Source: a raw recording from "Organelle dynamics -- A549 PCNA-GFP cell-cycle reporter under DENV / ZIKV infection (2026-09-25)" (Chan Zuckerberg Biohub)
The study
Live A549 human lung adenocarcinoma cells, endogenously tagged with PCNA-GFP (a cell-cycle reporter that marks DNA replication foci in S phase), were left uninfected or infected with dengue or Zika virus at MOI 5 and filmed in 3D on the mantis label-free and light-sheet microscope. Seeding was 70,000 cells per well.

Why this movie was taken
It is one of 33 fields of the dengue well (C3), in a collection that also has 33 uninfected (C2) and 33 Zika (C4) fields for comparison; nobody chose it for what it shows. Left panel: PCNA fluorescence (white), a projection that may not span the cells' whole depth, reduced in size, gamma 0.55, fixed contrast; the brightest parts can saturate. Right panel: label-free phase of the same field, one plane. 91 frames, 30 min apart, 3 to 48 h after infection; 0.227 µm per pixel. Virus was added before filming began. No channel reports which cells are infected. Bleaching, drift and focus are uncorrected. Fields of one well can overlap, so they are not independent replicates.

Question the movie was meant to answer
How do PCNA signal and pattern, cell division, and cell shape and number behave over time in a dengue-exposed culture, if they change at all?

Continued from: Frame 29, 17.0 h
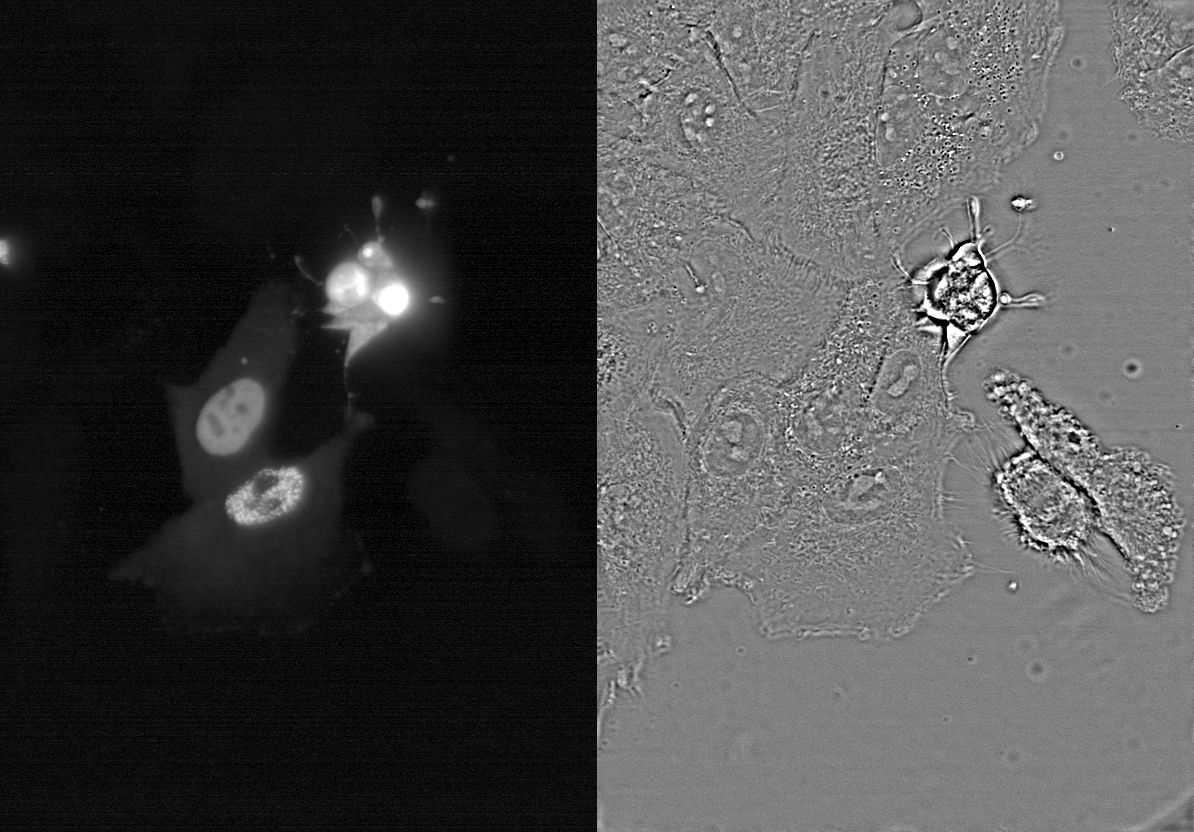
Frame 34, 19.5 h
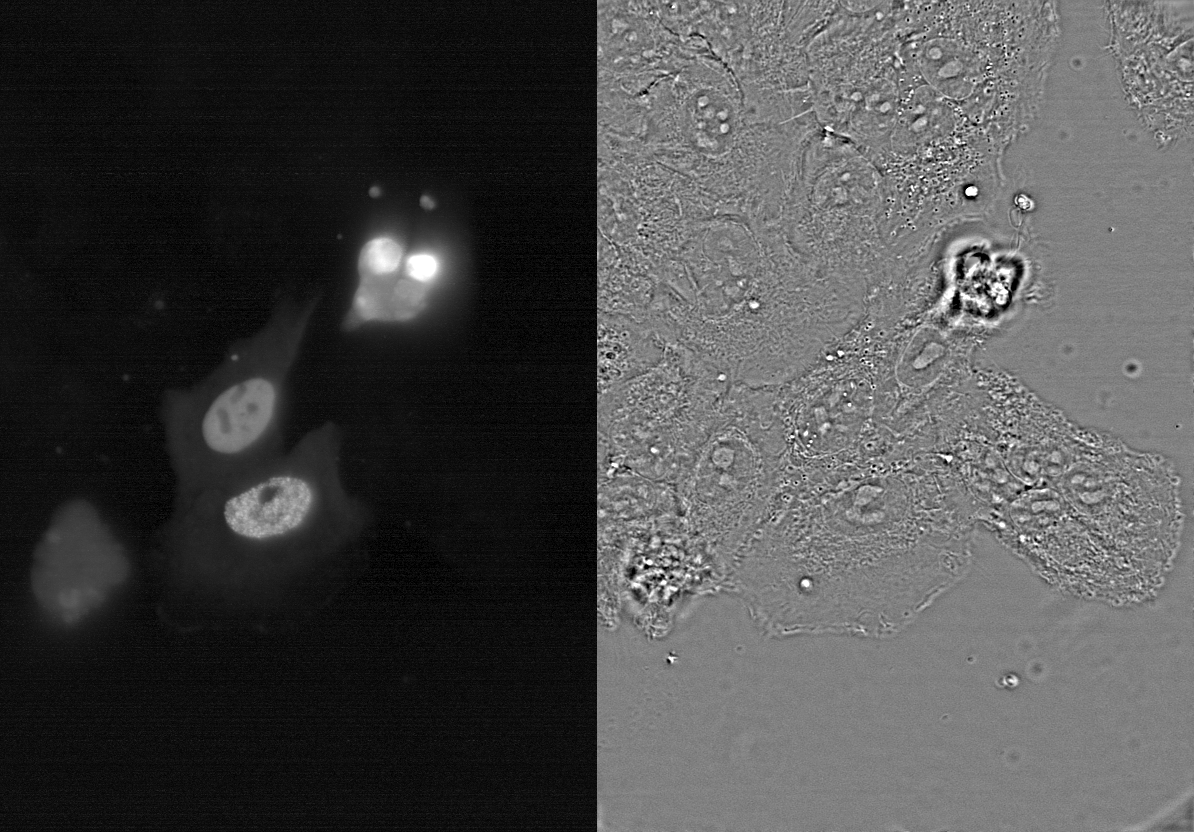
The lower labelled daughter keeps copying its DNA. Its PCNA foci, strong and separated by broad gaps at 17.0 h, become a finer speckle over most of the nucleus by 18.5 to 19.5 h, leaving mainly nucleolar gaps. Early or mid S phase, about 4 h in, is likely. Its sister, still diffuse 11.5 h after division, is probably in a longer G1.

The dying cell loses its tethers by 18.0 h, and its small blebs give way to smoother lobes by 19.0 h. It still holds soluble-looking PCNA around two bright condensed bodies, so gross lysis has not occurred.

PCNA-poor cells go on dividing. The edge pair flattens by 17.5 h with nuclei along its seam by 18.0 h, supporting mitotic exit. An upper-sheet cell rounded on retraction fibres at 17.5 h shows a metaphase-like band, and two nuclei stand there by 18.5 h. A cell at the sheet's inner side also rounds at 17.5 h and has respread, vesicle-rich, by 18.5 h, probably after mitosis.

A granular body with even PCNA appears beyond the lower sheet edge at 19.0 h amid shed fragments and rests on the sheet at 19.5 h. It is probably a loosely attached, dying cell, possibly the labelled one that withdrew nearby.

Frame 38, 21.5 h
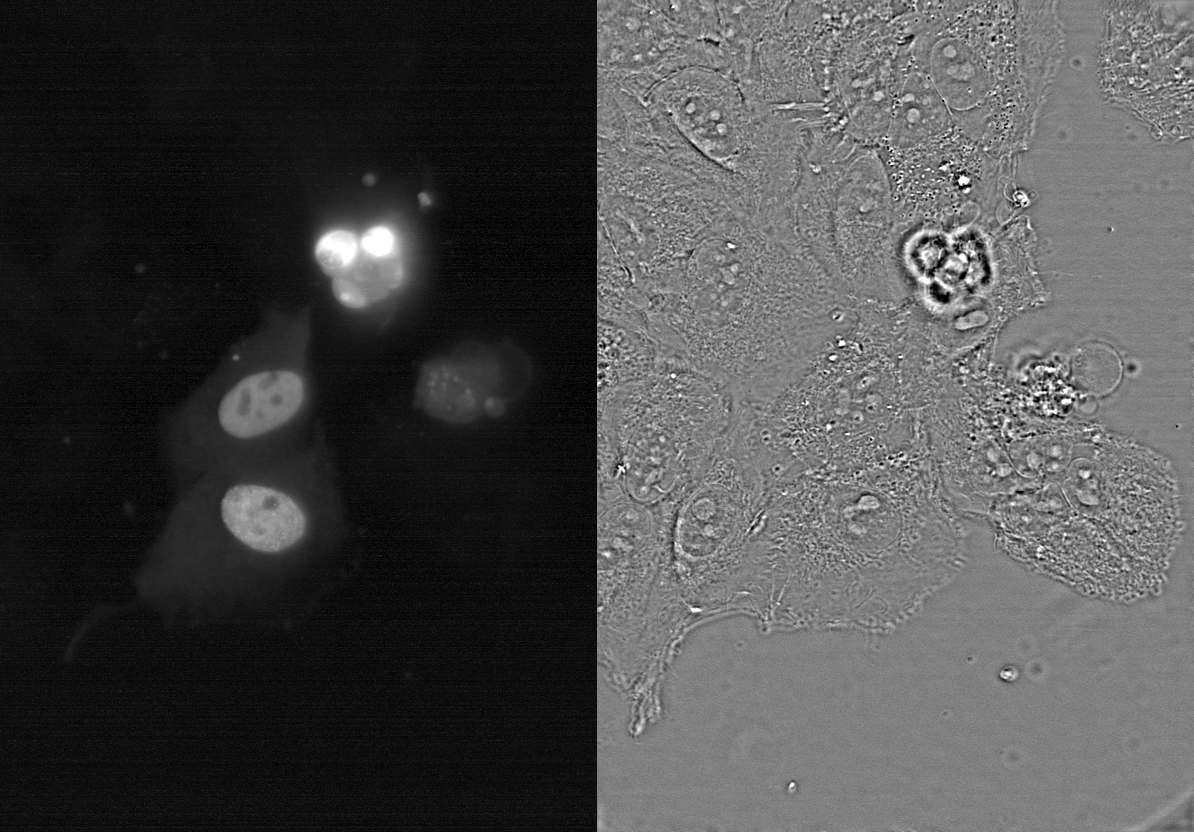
The granular body continues to behave as a loosely attached dying or dead cell. It dims and becomes clumpy by 20.0 h, then appears farther across the sheet at 20.5 and 21.0 h. By 21.5 h what is probably the same body lies beside the edge pair, with punctate PCNA and a large, clear membrane balloon. Such ballooning suggests failing cortical and osmotic control; its infection status is unknown. The lobed corpse has lost its pointed base and rounded into smooth lobes, still retaining PCNA.

The lower daughter's replication foci fade. Their contrast falls to about a third of its 16.0 h peak by 20.5 h, 5 h after onset, leaving a fine, weak texture that is still rougher than the sister's nucleus. This is not a normal S-phase exit: the parent cell's foci grew coarser and brighter before vanishing, whereas here no rim or late-S clusters appear. Forks may be slowing or shedding clamp, although PCNA alone cannot say whether synthesis continues. The sister's crisp nucleoli argue against general defocus. That sister remains diffuse 13.5 h after division.

The lower daughter extends a thin process along the sheet margin by 21.0 h, while a PCNA-poor cell spreads past the corpse onto open substrate, so the living sheet keeps remodelling.

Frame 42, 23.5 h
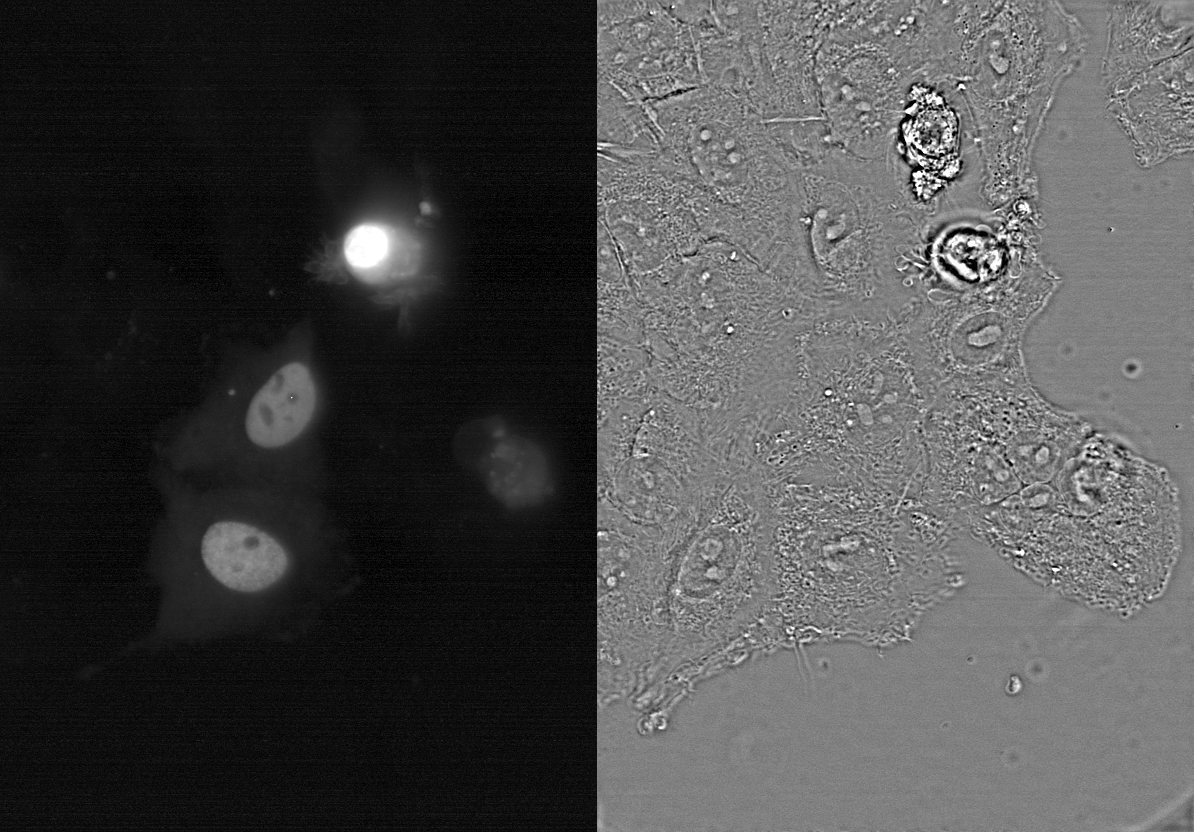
A second cell, PCNA-poor and just above the older corpse, is probably dying by apoptosis. It is spread and vesicle-rich at 21.5 h, a mass of blebs by 22.0 h, then a compact body with bleb clusters at both ends by 23.5 h. No daughters or plate appear, which argues against mitosis. Because it barely expresses the reporter, high PCNA-GFP cannot be the sole cause of death here; dengue is possible but unproven.

The older corpse fuses its lobes into one rounded body by 22.5 h, and ragged fronds surround it. Its cytoplasmic PCNA dims while one condensed ball stays bright, suggesting late membrane failure with slow loss of soluble protein. Engulfment ruffles from a neighbour could also explain the fronds. The ballooned body loses its blister by 22.5 h, then lies over the edge pair with a new one.

The lower daughter keeps its weak, fine PCNA texture 8 h after S-phase onset. That time alone is not long for S phase; the oddity is that strong foci faded early and no mid- or late-S pattern followed, which suggests perturbed replication. Its sister remains diffuse 15.5 h after division.

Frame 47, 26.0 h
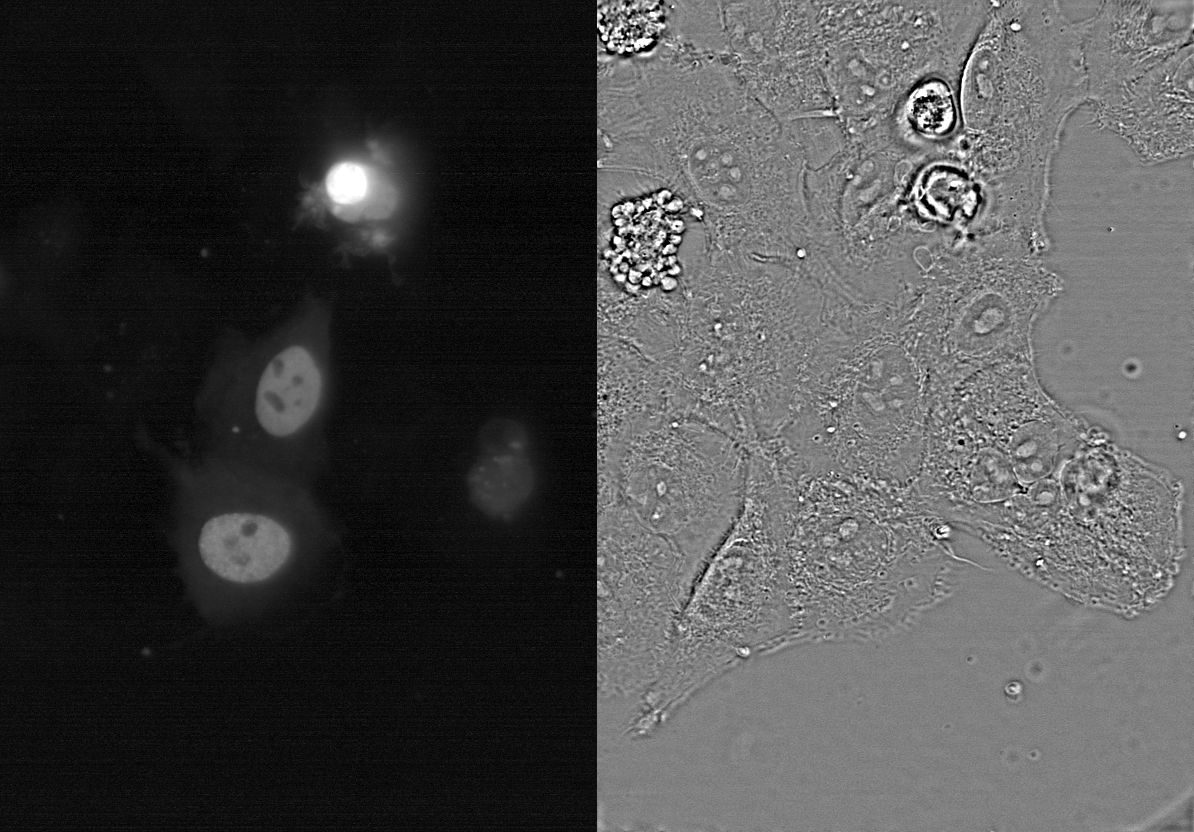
Cell death is spreading through the sheet: two more cells, on the side away from the open substrate, collapse into dense clusters of round blebs, one by 25.5 h and the other by 26.0 h. The second is in an area still flat and attached 30 min earlier, so the contraction is fast and resembles apoptosis more than mitosis. It shows only faint PCNA, again arguing against high reporter levels as the sole cause. The timing would suit dengue cytotoxicity, but contact, crowding or imaging stress remain possible from this field alone.

The earlier PCNA-poor dying cell loses its bleb clusters by 24.0 h and stays a compact ball. The labelled corpse keeps its bright condensed body and fronds while moving toward it, probably carried by living neighbours.

The lower daughter retracts its long process between 24.5 and 25.0 h. Its nucleus has grown about a fifth in area since 20.5 h, while PCNA texture weakens slightly further and still forms no late-S clusters. Replication has therefore probably slowed or stalled rather than advanced through its usual stages, though 10.5 h since the first foci is not long in itself. Its sister is still diffuse 18 h after division, so a prolonged G1 or a pause is likely.

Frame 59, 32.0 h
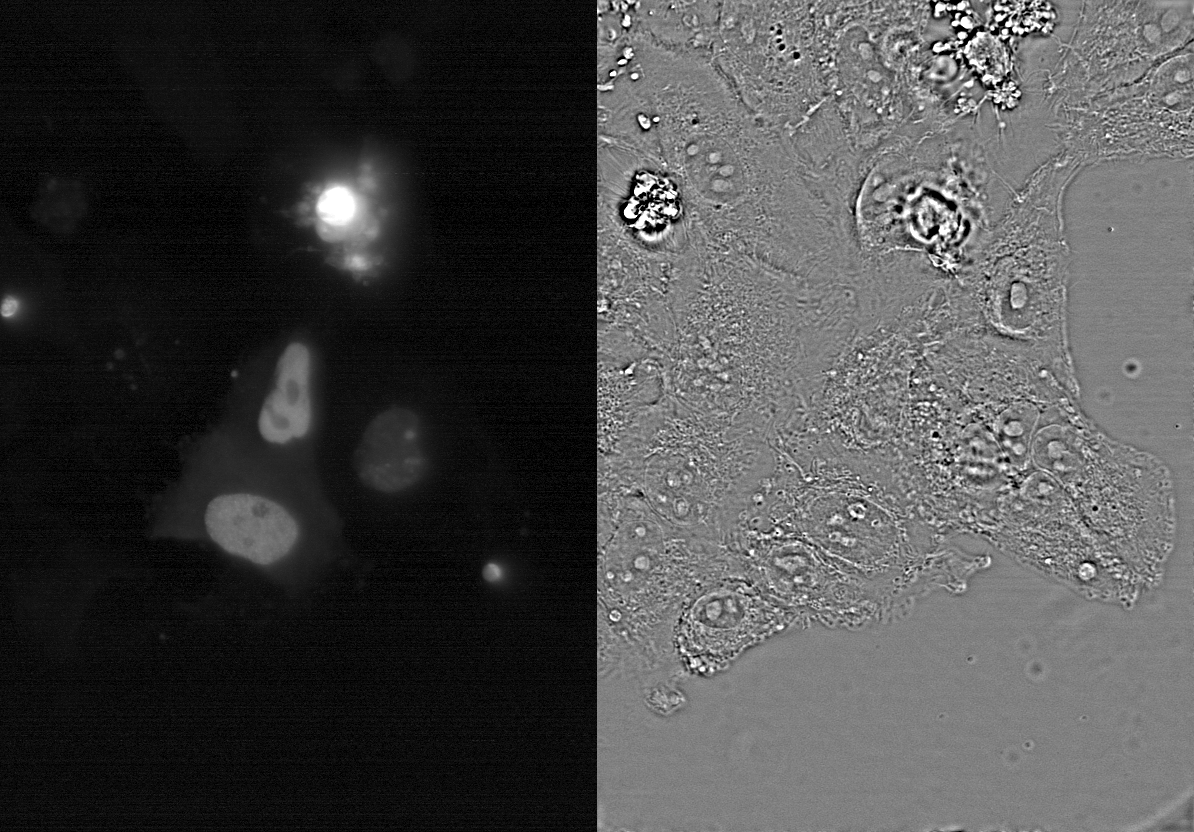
The culture now divides and dies side by side. A PCNA-poor spindle cell at the lower sheet margin yields two blebbing daughters by 27.0 h, which flatten with clear nuclei by 29.0 h. Meanwhile both recent bleb clusters condense or break up without producing daughters, supporting apoptosis, and a new one appears by 31.0 h, probably from the elongated cell beside the PCNA-poor corpse. Dengue remains only one possible cause.

The older corpse's condensed PCNA ball shrinks while its surrounding lobes fragment. By 31.0 to 32.0 h a smooth curved cell border partly encloses it, perhaps an engulfing neighbour. A PCNA-bright body that appears over the edge pair by 28.0 h and stays is probably an apoptotic fragment.

The upper daughter, still without foci 24 h after division, rounds its nucleus at 30.0 h, then becomes narrow and indented by 32.0 h. PCNA remains nuclear, so squeezing by its moving cell or neighbours is likelier than mitosis or envelope rupture. Its sister stays finely textured 16.5 h after S-phase onset, suggesting slowed or stalled replication.

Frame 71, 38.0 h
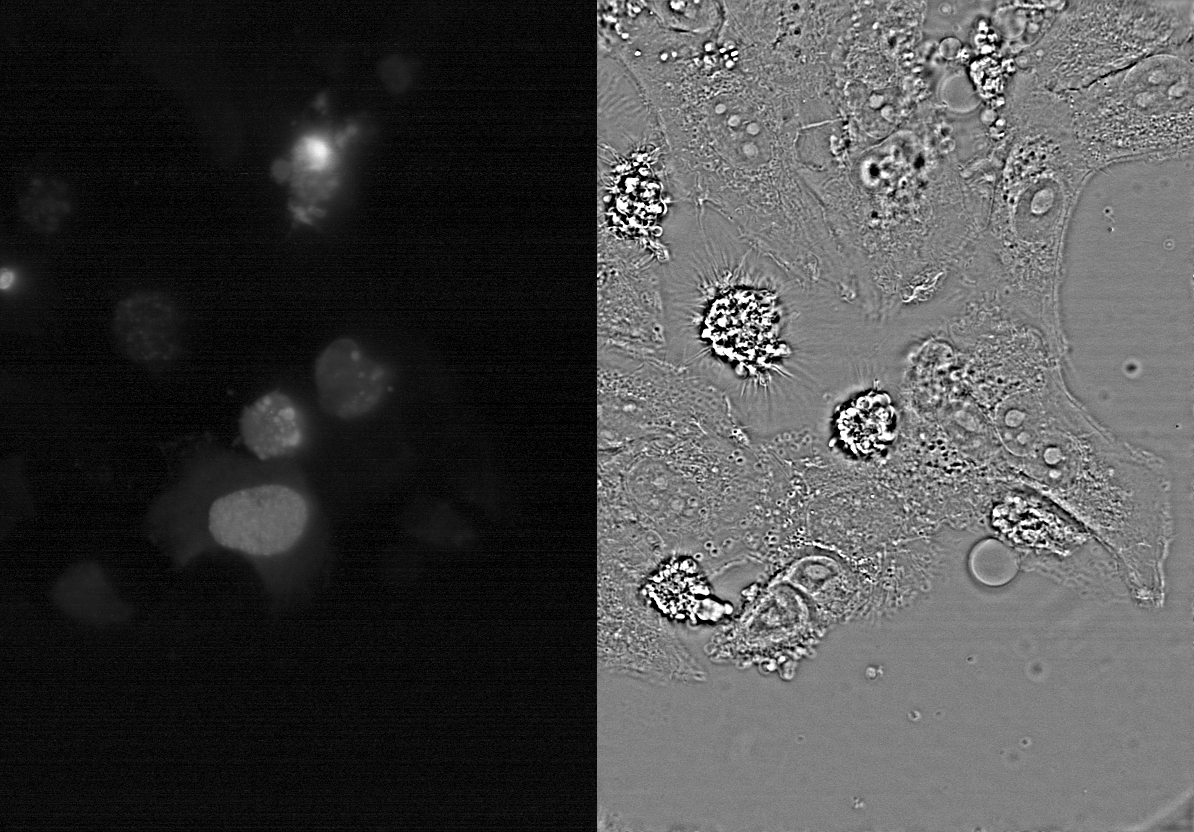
The upper labelled daughter dies, probably by apoptosis, without showing S-phase foci. Its squeezed nucleus folds and carries a small round lobe from 32.5 h, yet PCNA stays nuclear through 35.0 h, so the envelope still acts as a barrier. The nucleus shrinks to a rounded remnant at 35.5 h; by 36.0 h the cell has collapsed, with PCNA in clumps and blebs, and it is a granular ball by 38.0 h. The earlier deformation may have been early cell stress, not just squeezing.

The older corpse ruptures. At 33.5 h a smooth balloon about 15 µm across, filled with even PCNA, stands against it; by 34.0 h the balloon is gone and about half the corpse's PCNA signal with it. Soluble protein probably leaked into a blister or an engulfing vacuole that then emptied.

Death is accelerating: one sheet-edge cell contracts at 33.5 h and has a membrane balloon by 35.0 h, a large PCNA-poor cell blebs at 35.0 h and retracts on fibres, and a lower-margin cell blebs at 37.0 h. No daughters appear, which suits late dengue cytotoxicity, though infection is unproven.

The lower daughter survives with the same weak texture 22.5 h after S-phase onset, and its nucleoli lose contrast from about 33 h. Stalled or very slow replication remains likely.

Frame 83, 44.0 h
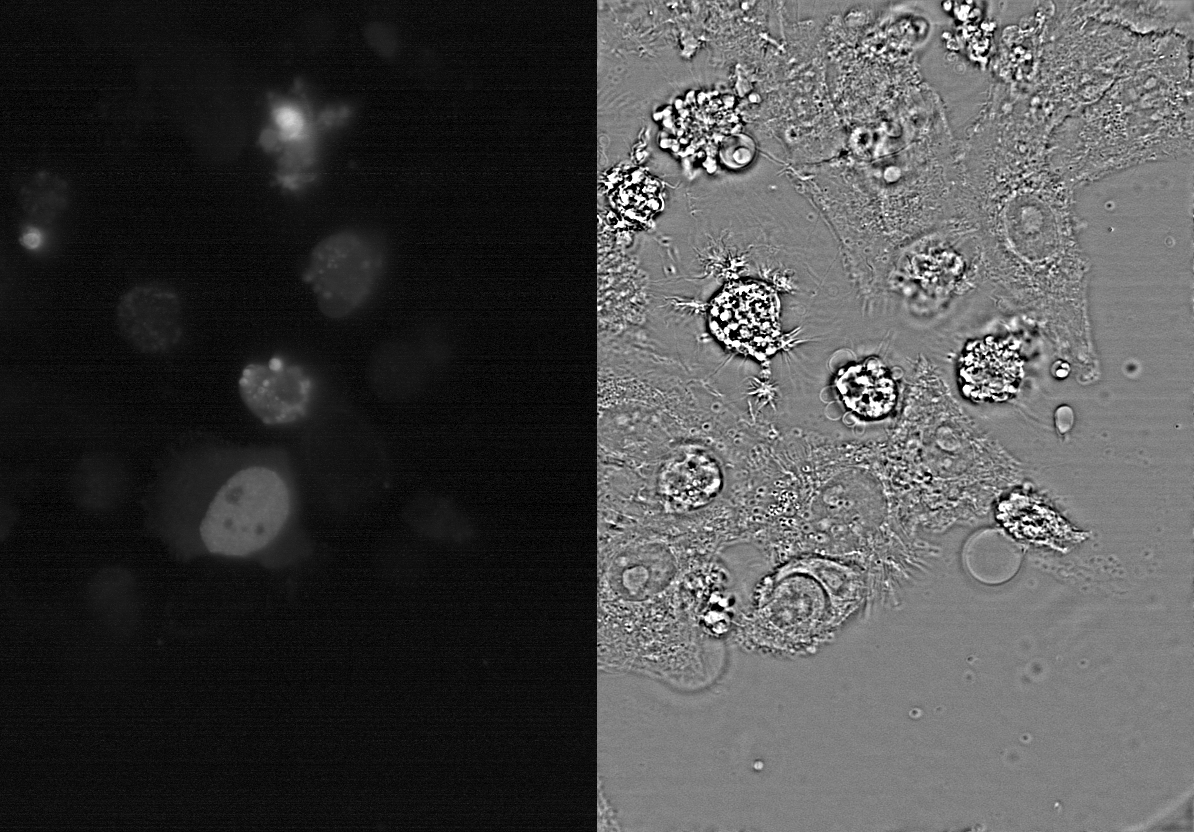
The culture still divides while it dies. An oval PCNA-poor cell in the upper sheet is rounded with a central band at 42.0 h, becomes two rounded daughters at 42.5 h and is flat by 43.0 h. A second cell, near the open edge, rounds on long retraction fibres with a band at 43.0 h and respreads by 43.5 h, probably also mitotic; a neighbour rounds as briefly at 38.5 h. Late division means that the field is not uniformly arrested.

At least three PCNA-poor cells collapse instead: one inside the sheet by 40.0 h, the spread cell at the open edge by 41.0 h, and a large upper cell between 43.5 and 44.0 h. The first two shrink from blebs to compact balls without daughters, so apoptosis is likely, and late dengue damage remains plausible. The dead upper daughter blebs most at 40.0 to 41.0 h, then contracts, still retaining clumped PCNA.

The lower labelled daughter shows no clear exit from its abnormal state. Its nucleoli, nearly invisible until 41.5 h, become sharp and dark again by 42.5 to 43.0 h, but the weak, fine PCNA texture around them hardly changes. Its nucleus is about 1.7 times its area at S-phase entry. Without late-S clusters, a stalled or aborted S phase cannot be told from a G2-like state.

